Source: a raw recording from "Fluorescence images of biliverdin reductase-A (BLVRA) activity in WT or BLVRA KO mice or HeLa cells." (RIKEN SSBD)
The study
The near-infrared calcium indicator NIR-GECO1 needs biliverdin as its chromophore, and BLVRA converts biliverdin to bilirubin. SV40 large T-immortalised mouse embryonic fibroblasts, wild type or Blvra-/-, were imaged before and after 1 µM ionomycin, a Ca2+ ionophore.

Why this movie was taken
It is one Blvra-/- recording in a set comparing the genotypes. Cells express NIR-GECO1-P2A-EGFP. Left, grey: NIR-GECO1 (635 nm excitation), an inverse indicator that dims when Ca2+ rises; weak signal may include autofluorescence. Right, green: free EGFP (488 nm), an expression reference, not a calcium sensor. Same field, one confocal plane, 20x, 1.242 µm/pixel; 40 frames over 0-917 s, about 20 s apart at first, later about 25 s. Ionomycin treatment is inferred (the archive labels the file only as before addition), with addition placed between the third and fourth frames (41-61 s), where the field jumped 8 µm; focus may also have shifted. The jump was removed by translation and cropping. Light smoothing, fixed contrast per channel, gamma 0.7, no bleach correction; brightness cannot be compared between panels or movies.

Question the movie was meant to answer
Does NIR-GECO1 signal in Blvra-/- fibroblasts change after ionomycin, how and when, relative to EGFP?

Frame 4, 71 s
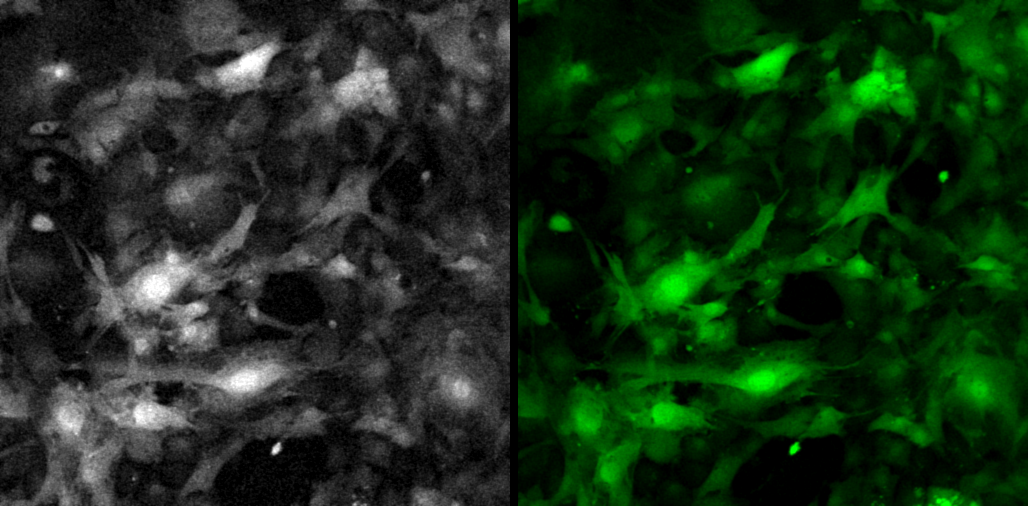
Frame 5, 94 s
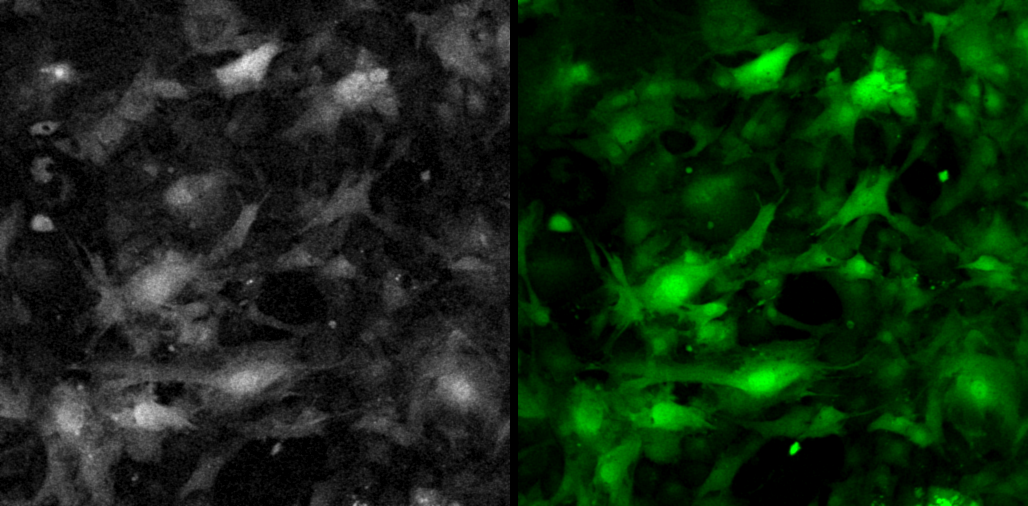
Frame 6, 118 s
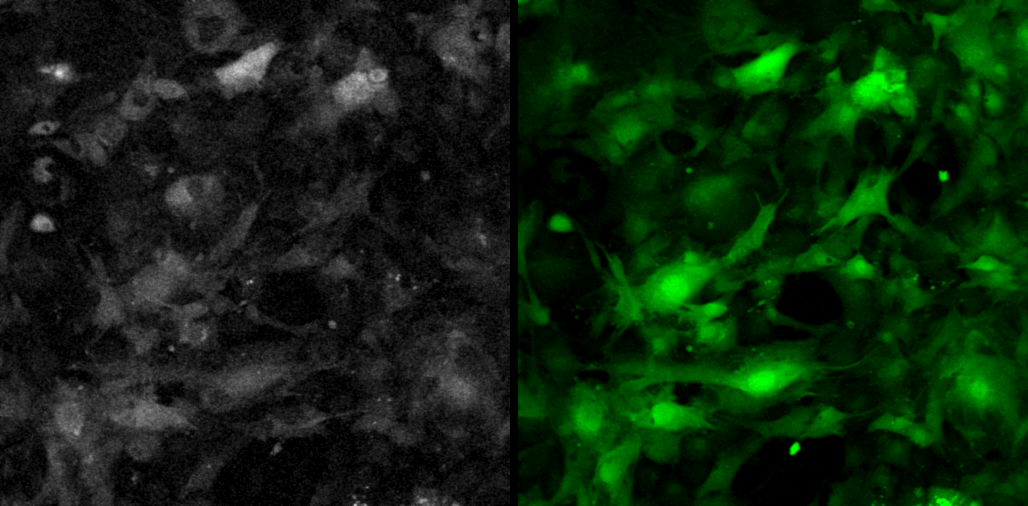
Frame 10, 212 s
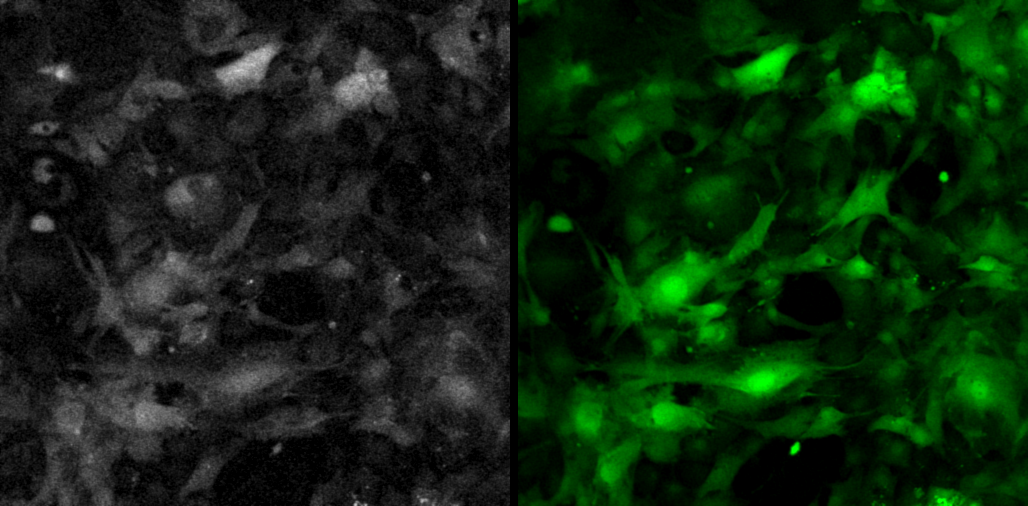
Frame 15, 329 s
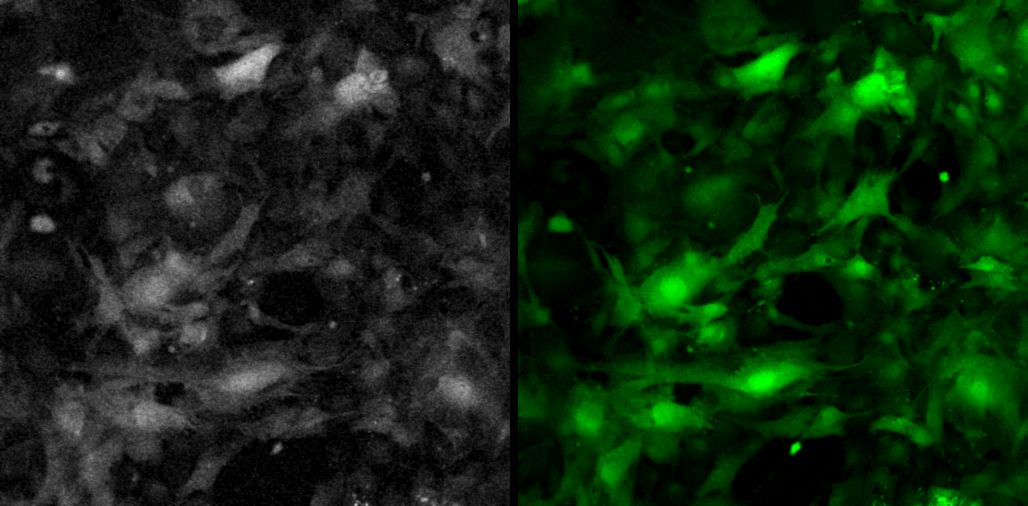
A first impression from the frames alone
A sensor-loaded cell stays dim while its neighbours recover, then loses its link and compacts. Seen: NIR-GECO1 is clear at the start, falls, and recovers very little while EGFP stays strong. The link to a neighbour thins by about frame 25 and breaks near frames 28-30. The body then becomes denser in EGFP. Inference: sustained Ca2+ could keep the sensor dim and drive contraction or adhesion loss. Lasting sensor damage is an alternative for the dimness, and pulling by the neighbour for the break. The long delay between the Ca2+ rise and the break is unexplained.

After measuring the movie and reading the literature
One treated fibroblast slowly pulls away from neighbour
After a presumed calcium-raising drug, one mouse fibroblast's calcium sensor dimmed and mostly stayed dim, and some nine minutes later the cell let go of a neighbour and drew in; other spots in the recording shrink back too, and staying dim did not predict shrinking.

The tests that the proposed cause needs are missing or went against it. There is no vehicle recording and only three frames precede addition. In 3 of 3 knockout movies EGFP images change no faster from frame to frame after addition than before, though that measure would miss slow local retraction. In 0 of 3 does weak sensor recovery go with retraction.

The event itself is real. In one stellate Blvra-/- fibroblast NIR-GECO1 falls to a quarter of its start between frames 4 and 6 while free EGFP is steady, the direction expected when Ca2+ rises. It then climbs slowly; per unit EGFP from 0.24 to 0.37 of baseline. The bridge to the lower-right neighbour thins from about frame 18 and parts in frames 27-30, about 600-670 s. The body then loses 6% of its thresholded area and gains 22% in mean EGFP. Summed EGFP also rises 15%, so a height change in this single plane contributes. The neighbour's edge hardly moves while the body's edge withdraws.

The cell does not stand apart. Of 79 regions it is 9th lowest in final sensor level, 18th lowest in recovered fraction and 5th lowest after EGFP normalisation. Most regions recover only partly. The break is the largest of 13 local EGFP-loss sites in the field, whose onsets span frames 11-31; so the long delay is one value in a broad range. KO3 and KO1 have 12 and 8 such sites.

Regions near loss sites recover as well as others in all three knockout movies. Their nadir is slightly deeper in KO2 (p 0.10) but shallower in KO3 (p 0.003). Sustained Ca2+ as the cause of this cell's break is therefore unsupported, though not excluded for a single cell.

Two accounts remain about equally likely. Ordinary slow tail retraction fits the unchanged rate. Mild Ca2+-driven contraction fits the excess of loss over gain sites in knockout movies and the rapid wholesale retraction in 2 of 2 wild-type movies. Ca2+-dependent fibroblast retraction through myosin light chain is published (PMC5390003). Myosin, adhesions and absolute Ca2+ are unmeasured here, and bleaching may hold the sensor down.

The source paper (PMC10511041) reports images 1 min after ionomycin; the passages read do not mention later recovery or shape. The genotype contrast in retraction is the only less ordinary lead. It survives a rough crowding match, but rests on five fields from one experiment with inferred dosing.

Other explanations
1. Ordinary motility or tail retraction unrelated to the drug (about 45%): see above; favoured by the unchanged frame-to-frame rate, disfavoured by net loss over gain and by wild-type retraction.
2. Low Ca2+ recovery drives this cell's retraction (about 8%). Across regions, retraction against recovered fraction rho = -0.05, -0.11, 0.04 and against nadir -0.18, 0.01, -0.13, none significant. Regions near loss sites (14, 13, 10) recover no less than others (0.28 v 0.28, 0.18 v 0.17, 0.28 v 0.26; p >= 0.5). In KO2 the near-site nadir is a little deeper (0.30 v 0.38, p 0.10), in the predicted direction; in KO3 it is shallower (0.49 v 0.39, p 0.003) and the EGFP-normalised end is higher (p 0.004), the opposite direction.
3. Pulling by the neighbour (about 5%): the neighbour's edge hardly moves after frame 23 and the body edge withdraws about 6 um. Slow tension before then is not excluded.
4. Focus or stage shift (about 5%): drift at most 0.5 px and steady field EGFP; a local height change of this cell is possible and fits the 15% rise in summed EGFP.
5. For the dimness alone: bleaching, lost sensor or autofluorescence instead of lasting Ca2+. Bleaching cannot make the 0.95 to 0.25 fall in two frames but could hold down recovery; NIR-GECO variants bleach about 4 times faster than miRFP720. Not separable here.

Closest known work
Nearest on retraction: PMC5390003 (passages opened): cancer-associated fibroblasts retract through Ca2+, CaMKII/RHO/ROCK/MYLK and MLC2; BAPTA-AM blocks it. Same: Ca2+-dependent fibroblast retraction. Differs: trigger is 12(S)-HETE, retraction read at 6 h, no ionophore in the passages read, no single-cell Ca2+. What is left as new here is only one uncontrolled single-cell example.
PMC10511041 (source, passages opened): same cells, sensor and drug; 1-min dimming only.
PMC9913253 (passages opened): ionomycin raises Ca2+ and is tied to actin cortex contraction and lost protrusions; suspended breast tumour cells, 5 uM.
PMC7723245 (passages opened): NIR-GECO bleaching and ionomycin-treated HeLa; relevant to poor recovery only.
PMC3918691 (search abstract only): ionomycin disrupts actin and releases microparticles in lymphoma cells.
PMC6393164 (original NIR-GECO1 paper): could not be opened.

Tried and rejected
Neighbour pulling and focus or drift as the main cause. Low recovery predicting retraction: two measures in three knockout movies, no consistent relation; one weak trend for (KO2 nadir) and two significant results against (KO3). My own first claim of a general drug-driven retraction in the knockout: lowered, because frame-to-frame EGFP change does not rise after addition. A rank correlation of recovered fraction with EGFP change was positive (0.25-0.46) but is expected when material enters or leaves a region, so was not used. The pixel-loss measure does find the obvious wild-type retraction, and the change-rate measure rises there from 0.062 to 0.53 and 0.035 to 0.30, so both can detect large cases. Automatic neighbour-edge detection failed while the bridge was intact. Wild-type per-cell recovery not used because cells leave their regions.

